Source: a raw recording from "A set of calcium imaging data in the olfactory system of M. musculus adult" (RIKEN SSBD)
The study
In vivo two-photon GCaMP imaging of the adult mouse olfactory system (sensory neurons, their axon terminals in glomeruli, and mitral/tufted cells), comparing activity during nasal airflow and during odors at several dilutions.

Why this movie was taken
It is one of many odor trials, a narrow strip scanned fast (about 28 Hz) to follow single sniff cycles. The mouse is living and tracheotomized, with artificial sniffing (one cycle per 0.6 s, inferred). GCaMP3 reports calcium in mitral/tufted cells (dendrites in glomeruli, inferred). Odor: valeraldehyde 1:100 (inferred from a label), for 12 s; onset near 55 s is inferred, not recorded. Both panels show the same 274 x 24 µm strip. Top: fluorescence. Bottom: dF/F against the mean of 48-53 s, blurred by 4 µm: black no change, red +30%, yellow +80%, white +150% or more, blue -25%, cyan -50%. 294 frames, 0.095 s apart, each the mean of 3 scans, cover 48.0-75.9 s of an 81 s recording. No motion or bleaching correction; no breathing trace.

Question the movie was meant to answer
Does mitral/tufted cell calcium signal change around the odor exposure and with the sniff cycle, and if so where and when in the strip?

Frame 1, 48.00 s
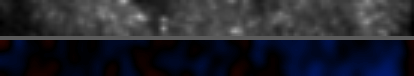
Mitral and tufted cells, the output neurons of the olfactory bulb, here rest under artificial sniffing before the odor. Each cell typically sends a primary dendrite into one glomerulus, where its tuft receives glutamate from the axons of sensory neurons sharing one receptor type. Periglomerular and other local interneurons shape that input, so an odor can raise firing in one glomerulus and suppress it in its neighbour. Sensory neurons in other work also respond to airflow itself, so clean-air sniffing can drive the bulb rhythmically. GCaMP3 reports the resulting calcium, but its slow decay smooths cycles of about 0.6 s.

The strip is long enough to cross several glomeruli. Mottled neuropil with brighter puncta, probably tuft branches, is interrupted by a darker gap about a third of the way along, perhaps a border between glomeruli or a vessel; boundaries are uncertain without an anatomical map.

Calcium is near its pre-odor mean over most of the strip, with only weak, scattered deviations. The third farthest from that gap sits modestly below its mean as a broad, coherent patch. This could be the trough of a sniff-driven rhythm, slower spontaneous activity or slight tissue movement; one frame cannot separate them. The coming valeraldehyde tests which dendrites depart from this state.

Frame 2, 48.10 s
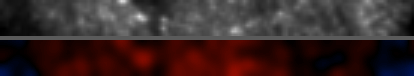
Calcium probably rises together in many mitral and tufted dendrites, the pattern expected if one sniff delivers a volley of sensory input to several glomeruli. Within about 0.1 s, GCaMP3 signal across the middle of the strip, on both sides of the dark gap, moves from near its mean to modestly above it: about 7% on the near side and 10% beyond, with patches near 15%. The far third recovers from its dip to about baseline, while both extreme ends stay close to theirs, so the change is broad but uneven.

Odor is not yet expected, so airflow-driven receptor input or spontaneous, network-wide activity are the likely sources. The speed is within reach of GCaMP3, whose half-rise at 37 °C can be about 40 ms at saturating calcium (PMC4630588). A small axial shift of the pulsating brain could also brighten many dendrites at once; the puncta keep their positions, which argues only against a large sideways shift. One step cannot establish a rhythm: sniff drive predicts a fall and another rise about 0.6 s later.

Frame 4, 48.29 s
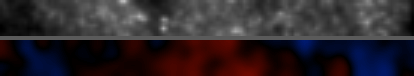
Calcium now falls back in the dendrites toward both ends of the strip but stays raised in the middle, so the shared rise is separating by region. Tufts just beyond the dark gap crest at about 12% above their mean and still hold 8%. Those on the near side of the gap return to baseline, and the far band slips to about 6% below, mostly in the last 0.1 s. Neighbouring tufts may belong to different glomeruli, whose receptors, and so their airflow drive and local inhibition, differ; that could make the central response outlast the others.

A fall beginning about 0.2 s after the rise fits the falling phase of a 0.6 s sniff cycle, but less than one cycle has passed. Calcium leaves GCaMP3 with a half-time near 0.13 s at 37 °C (PMC4630588), so a drop this small and quick is possible, though noise or slight axial movement may contribute. The uneven pattern makes a uniform brightness change unlikely, but not tissue tilt.

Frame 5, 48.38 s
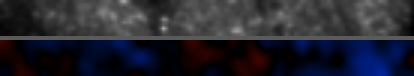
The central tufts now join the fall, so most of the strip sits at or slightly below its pre-odor mean. Just beyond the dark gap, calcium drops from about 8% to 2% above its mean within 0.1 s. Dendrites on the near side slip about 3% below theirs, and the far band stays lowest, about 9% down. The central tufts thus lag the flanks by only about one frame, weakening my suggestion that a separate glomerular drive sustains them.

If this is a sniff cycle, receptor input is probably waning between airflow pulses while local inhibition curbs mitral and tufted firing and pumps and exchangers clear calcium. The drop looks steep only when measured from the mean, which is itself a level set by ongoing activity and not zero calcium; a loss of some 6% of fluorescence in 0.1 s is within GCaMP3's speed. A sniff-driven rhythm predicts another rise near 48.7 s. The mouse breathes through a tracheal tube, so its lungs need not follow the nasal pulses, and rhythm locked to the nasal cycle would favour airflow over breathing movement.

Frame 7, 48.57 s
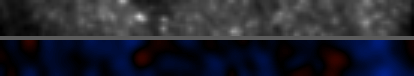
Calcium in these mitral and tufted dendrites reaches a shared low, then begins a weak, patchy recovery. Near 48.48 s almost the whole strip lies below its pre-odor mean, including the central tufts, and the far third is deepest at perhaps 15% down. By 48.57 s that region is only about 5-10% low, and a small patch beside it edges above its mean. If airflow drives this, receptor input has probably lapsed between pulses, and the recovery could be the start of the next one. The low follows the one at 48.00 s by roughly 0.5 s, compatible with a 0.6 s sniff at this sampling, but two lows do not establish a rhythm.

One bright punctum at the near edge of the dark gap climbs over both steps, from about 10% below its mean to 10% above, while its neighbours stay low. That may be calcium entry into one dendritic branch or a cell body, though slight axial movement could also brighten so small a structure.

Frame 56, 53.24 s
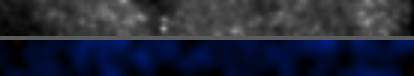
Mitral and tufted cells still follow a shared rhythm rather than a new state: calcium is again low across nearly the whole strip, about 2-5% below its mean, as at 48.57 s. Eight broad peaks have passed since then, spaced 0.60 s apart, and the latest, at 52.95 s, lifted calcium by 7-10% on both sides of the dark gap and in the far band. So regular a beat, at the period inferred for artificial sniffing in a tracheotomized mouse, strengthens the case for nasal airflow drive over free breathing. Because the reference mean averages over such cycles, these lows are troughs, not evidence of inhibition.

The two sides of the gap and the far band crest together, within about 0.03 s on average, as expected if one airflow pulse reaches several glomeruli at once. The zone two-thirds along follows only weakly, with about half their modulation, so its receptors may be less sensitive to airflow. In other work, airflow drives about half of glomeruli at the sensory axon level and more at the mitral level (PMC13116878). Sideways movement in the cycle is negligible, though axial movement remains possible. The punctum by the gap no longer stands out and merely rises with its neighbours.

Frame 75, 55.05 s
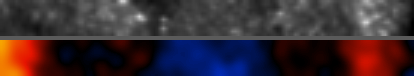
Valeraldehyde has probably reached the epithelium and is recruiting some glomeruli but not others. Until about 54.9 s the dendrites follow further sniff-like cycles; in the latest, calcium climbs to about 10% above its mean on the near side of the dark gap by 54.76 s, then falls. During that fall, two regions break away. Tufts at the extreme near end start rising at 54.95 s and reach roughly 50% by 55.05 s, and a far band jumps from about 3% below its mean to nearly 20% above in that last step.

Sensory axons with valeraldehyde-responsive receptors probably release glutamate onto these tufts. The near end is dim at rest, so its exact percentage is uncertain, but it brightens visibly in absolute terms too; the far band is bright, so its gain is substantial. Tufts beyond the gap sink to about 10% below their mean; that could be a deep sniff trough or early lateral inhibition. Opposite changes rule out uniform brightening, though not tilt; persistence across sniffs would support an odor response.

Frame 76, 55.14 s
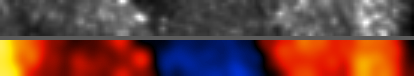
Odor recruitment is spreading to more mitral and tufted dendrites, while the tufts just beyond the dark gap stay out of it. In about 0.1 s, calcium in the zone two-thirds along jumps from near its mean to almost 40% above, one frame behind the neighbouring far band, now near 50%. That zone was the weakest in the pre-odor rhythm, so its glomerulus probably gets little airflow drive but strong valeraldehyde input. The near end climbs to about 90%. The near side of the gap goes from baseline to 18% in the same step, already above its usual sniff peaks of 5-13%, so odor drive has probably reached it too.

The unresponsive tufts hold at 10-12% below their mean, a little deeper than any earlier trough there. They span about 70 µm between fairly sharp borders, a plausible glomerular width, so their receptor type may not bind valeraldehyde. Lateral inhibition could hold them down, but a deep trough looks similar; missing the sniff peak due near 55.3-55.4 s would favour inhibition. Rises at this size, on both sides of an unchanged region with puncta in place, make tilt a poor explanation.

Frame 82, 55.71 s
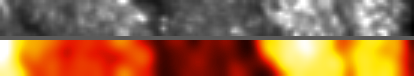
Valeraldehyde drive now persists into a second sniff-like cycle, and glomeruli differ in how deeply each cycle modulates them. The near end is driven hardest at first, its extreme edge exceeding 120% above its mean from 55.33 s with almost no sniff-paced dip. Dendrites two-thirds along reach roughly 100% by 55.43 s and dip only to 86% before rising again. The far band peaks above 70%, falls to about 50% at 55.52 s and recovers to nearly 80% by 55.71 s, about 0.6 s after its first jump, as a new volley of receptor input would produce. Denser odor input, or calcium that clears slowly after strong drive, could hold up the less modulated regions.

The tufts beyond the gap do not miss their sniff peak: calcium climbs to 24% at 55.43 s, then declines. My earlier suggestion of sustained inhibition is therefore not supported; their low was mainly a trough, although brief inhibition remains possible. The near side of the gap reaches 57% at 55.43 s and falls to 38%, so its odor recruitment is as prompt as that of the zone two-thirds along but weaker. Both sides of the gap are still falling as the far regions rise again, so the glomeruli no longer share one phase.

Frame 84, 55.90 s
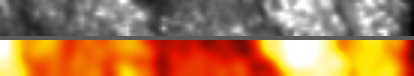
Tufts on both sides of the dark gap now join the second odor-period cycle, later than the strongly driven glomeruli. Just beyond the gap, calcium climbs from 14% above its mean to 30% by 55.90 s, mostly in the last 0.1 s, and the near side climbs alongside it from 38% to 52%, while the far band, which had already rebounded, has crested and holds near 75%. That supports a phase lag of 0.1-0.2 s or more; strong odor input often brings mitral and tufted cells to threshold earlier in a sniff, though local inhibition could also delay these glomeruli.

The tufts beyond the gap rise from a trough above their mean and are at twice their largest pre-odor peak of about 15%, so my suggestion that their receptors may not bind valeraldehyde is weakened; weak odor drive, or spillover from neighbours, is more likely.

The zone two-thirds along builds further, its core reaching the 150% ceiling, probably because calcium adds up across sniffs faster than it clears.

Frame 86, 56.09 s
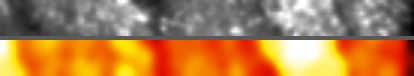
The glomeruli are now in opposite phases of the same sniff-like cycle: the far band's dendrites lose calcium while those on both sides of the dark gap still gain it. The far band falls from 75% to 48% above its mean in 0.2 s, back to its trough level of about 0.6 s earlier, as expected if its receptor input lapses between pulses; GCaMP3's half-decay near 0.13 s at 37 °C (PMC4630588) allows this speed.

Calcium beyond the gap climbs steadily to 47%, about twice its previous peak. A response that grows from sniff to sniff favours weak, late odor recruitment over airflow drive alone, through their own receptors or spillover. The near side rises in step, from 52% to 62%, so this is the same delayed sniff volley and only slightly above its previous peak of 57%. Both trail the far band by nearly 0.3 s in this cycle, and the opposite changes rule out uniform brightening, though not tilt.

The zone two-thirds along crests near 135% and has just begun to fall, 0.1-0.2 s behind the far band, while its core sits at the display ceiling, which can hide modulation. The near end has passed its maximum and slips from about 130% to 115%, the first sign of adaptation.

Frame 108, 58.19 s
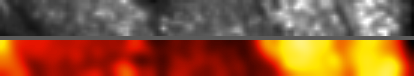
Odor drive persists but is being redistributed: most dendrites partly adapt, while the far band holds its response. Near-end calcium falls most, from about 115% above its mean to 40-50% at the extreme edge within 2 s. Comparing sniff peaks, calcium declines from about 135% to 110% two-thirds along, from 62% to 49% on the near side of the gap, and from 47% to 38% beyond it. The far band instead keeps peaking at 84-89%, while its troughs lift from 35% to 50%, so more calcium is carried between pulses. Receptor desensitization, or GABA acting on sensory terminals, could cause the decline; in a GCaMP2 study, habituation after a 30 s odor reflected the sensory neurons more than their terminals (PMC4585128). Such unequal trends make bleaching alone unlikely.

Each glomerulus keeps its place in the sniff: the far band bottoms near 58.0 s and climbs to 77%, as calcium beyond the gap drops from 38% to 15%.

The growth I reported beyond the gap has not continued: its peaks held near 46% for two more sniffs, then fell, though its trough remains above pre-odor lows. The zone two-thirds along now clearly follows the sniffs, swinging between about 110% and 75%; the display ceiling may have hidden this earlier.

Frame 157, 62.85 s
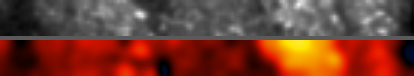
Odor drive continues but adapts unequally, leaving the zone two-thirds along as the main sustained responder. Its sniff peaks ease from about 110% above the mean to 90%, with a core near 105%. The far band's peaks fall further, from 88% to 58%, so the plateau I described was temporary. The near end loses most, from about 50% to 10-15% at its extreme edge and with little sniff modulation left; a glomerulus that answered first and strongest has almost stopped responding although the odor is expected to continue. Receptors highly sensitive to valeraldehyde may have desensitized most at this concentration.

On both sides of the dark gap, dendrites fall to 3-8% in troughs and reach only about 20-25% at peaks, approaching the size of their airflow rhythm. Their peaks still trail the far band's by 0.2-0.3 s, so timing survives while amplitude declines. Receptor desensitization and GABA acting on sensory terminals could both contribute; their strength may differ between glomeruli.

The tissue has shifted sideways by only about 1 µm, which can alter single puncta but does not explain the near end's smooth decline, repeated in three other trials of the same strip; axial drift could still adjust the exact values.

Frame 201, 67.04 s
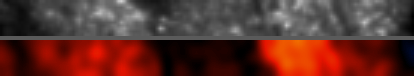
Adaptation has deepened late in the expected odor period, but valeraldehyde still drives the far glomeruli in every sniff. Calcium two-thirds along now peaks at about 65% above its mean, down from 90%, and falls to 35-40% in troughs. The far band still surges, but only to about 40%, and drops to 11%, so less calcium is carried between pulses.

The tufts just beyond the dark gap now peak at only 8-10% and dip about 5% below their mean, a swing of the same size as before odor. Net odor excitation there is probably almost gone, leaving a rhythm of airflow size, but one that crests about 0.1 s later in the cycle than before odor. Some odor input or local inhibition must therefore still set its timing.

The two sides of the gap, which I grouped in timing, have separated: calcium beyond it crests about 0.1 s after the far band, but the near side peaks 0.3 s after, at 21%, consistent with separate glomeruli. The far regions have just passed a peak at 66.76-66.85 s, so the current low is an ordinary trough so far; odor offset, expected near now, would show as missing later peaks.

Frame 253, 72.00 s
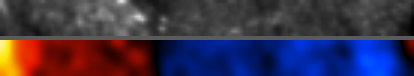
Valeraldehyde drive ends in the far glomeruli just as a second response begins at the near end. No sniff peak follows the one at 66.76-66.85 s: calcium decays smoothly from about 67.1 s, crosses its mean by 67.3 s in the far band and 67.6 s two-thirds along, and settles about 22% and 16-17% below with almost no sniff rhythm. That places odor loss about 12 s after onset, matching the exposure. So flat a floor suggests that these dendrites have lost both their resting activity and their airflow response. Receptor adaptation, presynaptic GABA or post-burst hyperpolarization could do this; bleaching alone would not spare the near side or remove the rhythm.

Near-end dendrites, almost silent at the end of odor, rise from 67.52 s and build over successive sniffs to peaks of 95-100% by 71.2 s, pulsing every 0.6 s. The same rise after offset occurs in three other trials of this strip, and the same dendritic pattern lights up as at odor onset, so focal drift is unlikely. Probably their receptors recover as residual odor thins, or inhibition from the far glomeruli lifts; off-responses occur in a few percent of glomerular regions elsewhere (PMC3578271).

The near side of the gap pulses with the near end, from 5% at 71.52 s to 28% at 71.81 s. Beyond the gap, calcium sits 7-16% low and falls as the near side rises, so it is almost in antiphase, hinting at lateral inhibition.

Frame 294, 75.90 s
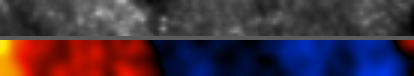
Several seconds after offset, the near-end response is waning while the odor-driven far glomeruli begin to recover. Near-end peaks grow to about 105% above the mean near 73 s, then shrink to 81% by 75.42 s, with lower troughs. Near-side dendrites fall from 25% at 75.33 s to 3% at 75.71 s, then regain 20% by 75.90 s. That swing is about 1.7 times the pre-odor one and crests about 0.2 s later in the sniff, the delay seen during odor, so this is not simply the airflow rhythm resumed: lingering odor or an altered balance of inhibition probably still shapes it.

Beyond the gap, the tufts climb from 13% low to near their mean at 75.80 s, and slip just as the near side rises. Their crest has returned to its pre-odor place in the sniff, though the rhythm is smaller. They now lead the near side by about 0.2 s, whereas before odor the two crested together. That separation fits different glomeruli, with airflow again setting the pace of one, or inhibition from the near side cutting it short.

The far band's deficit shrinks from 22% to about 14%, and the zone two-thirds along from 16% to about 13%, both with only faint modulation. Partial recovery argues against bleaching as the whole cause, and fits slow release from adaptation or inhibition; without a recorded return to baseline, its duration is unknown.

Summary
In this bulb, sensory axons excite mitral and tufted dendrites within glomeruli while local interneurons shape their output; GCaMP3 reports the resulting calcium. Before odor, strip-wide rises and falls of about 5-10% repeat every 0.60 s and crest together on both sides of the gap and in the far band, fitting airflow-driven input. From 54.95-55.14 s, probable valeraldehyde arrival recruits the near end, the far band, the zone two-thirds along and the near side of the dark gap; tufts beyond the gap respond later and more weakly. Calcium two-thirds along peaks near 135% above its mean at 55.90 s, its core at the display ceiling, then adapts to sniff peaks near 65% by 66.85 s. The far band holds peaks of 80-90% until about 58.9 s before falling to 40%, while the near end drops from about 130% to 10-15% by 62 s. From about 67.1 s the far glomeruli lose their drive and settle on a flat floor 16-22% below their mean. The near end instead rises again from 67.52 s and pulses with each sniff to about 105% near 73 s, with the near side of the gap pulsing in step. By 75.90 s the far deficit has shrunk to about 13-14%.

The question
Yes for the calcium changes, partly for their causes. Calcium rises from about 55 s, most at the near end and two-thirds along, then in the far band, and least just beyond the dark gap; it changes again at about 67.1 s, 12 s later. Sniff-paced modulation at 0.60 s runs through the recording, with amplitudes of 3-7% before odor and about 17% in the far glomeruli during it. Phase differs between regions from the first odor sniffs on, which argues against uniform brightening. Three other valeraldehyde trials of this strip show the same period, the near-end on- and off-responses and the far floor, so chance drift is a poor explanation. Trials also differ: in trial 1 the far band dropped to its floor by about 60-61 s while the zone two-thirds along kept responding, which suggests separate glomeruli. The movie cannot prove that valeraldehyde or airflow causes these changes, because valve and airflow traces and a blank trial are missing. Axial movement could affect small changes, and glomerular identities remain inferred.

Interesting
1. The near end responds strongly to onset, nearly stops during odor, then answers again after offset. I had favoured focal drift, but the rise recurs in all four trials and the same dendritic pattern lights up as at onset. Highly sensitive receptors that desensitize at full concentration and recover as residual odor thins could do this, as could release from inhibition. Confidence is high for the event, low for its cause. Vary concentration and duration, and image sensory terminals.

2. Odor splits one shared sniff phase into several. Before odor, the near side, the tufts beyond the gap and the far band crest within 0.03 s of each other. During odor, the tufts beyond the gap trail the far band by 0.14-0.19 s and the near side by about 0.22 s. Afterwards the tufts beyond the gap return to their old phase, but the near side stays about 0.2 s late, leaving them nearly in antiphase. Input strength or lateral inhibition may set timing. Confidence is high for the shifts. Record airflow and block local GABA receptors.

3. The zone two-thirds along and the far band fall below their pre-odor mean and lose their rhythm after odor. The flat floor recurs across trials and partly recovers, so silenced resting activity is likelier than bleaching. In other work, suppressed mitral and tufted calcium nearly always came with reduced glutamate input (PMC8059884), so adaptation of sensory input is a leading cause. Confidence is moderate. Use longer recordings with glutamate imaging.

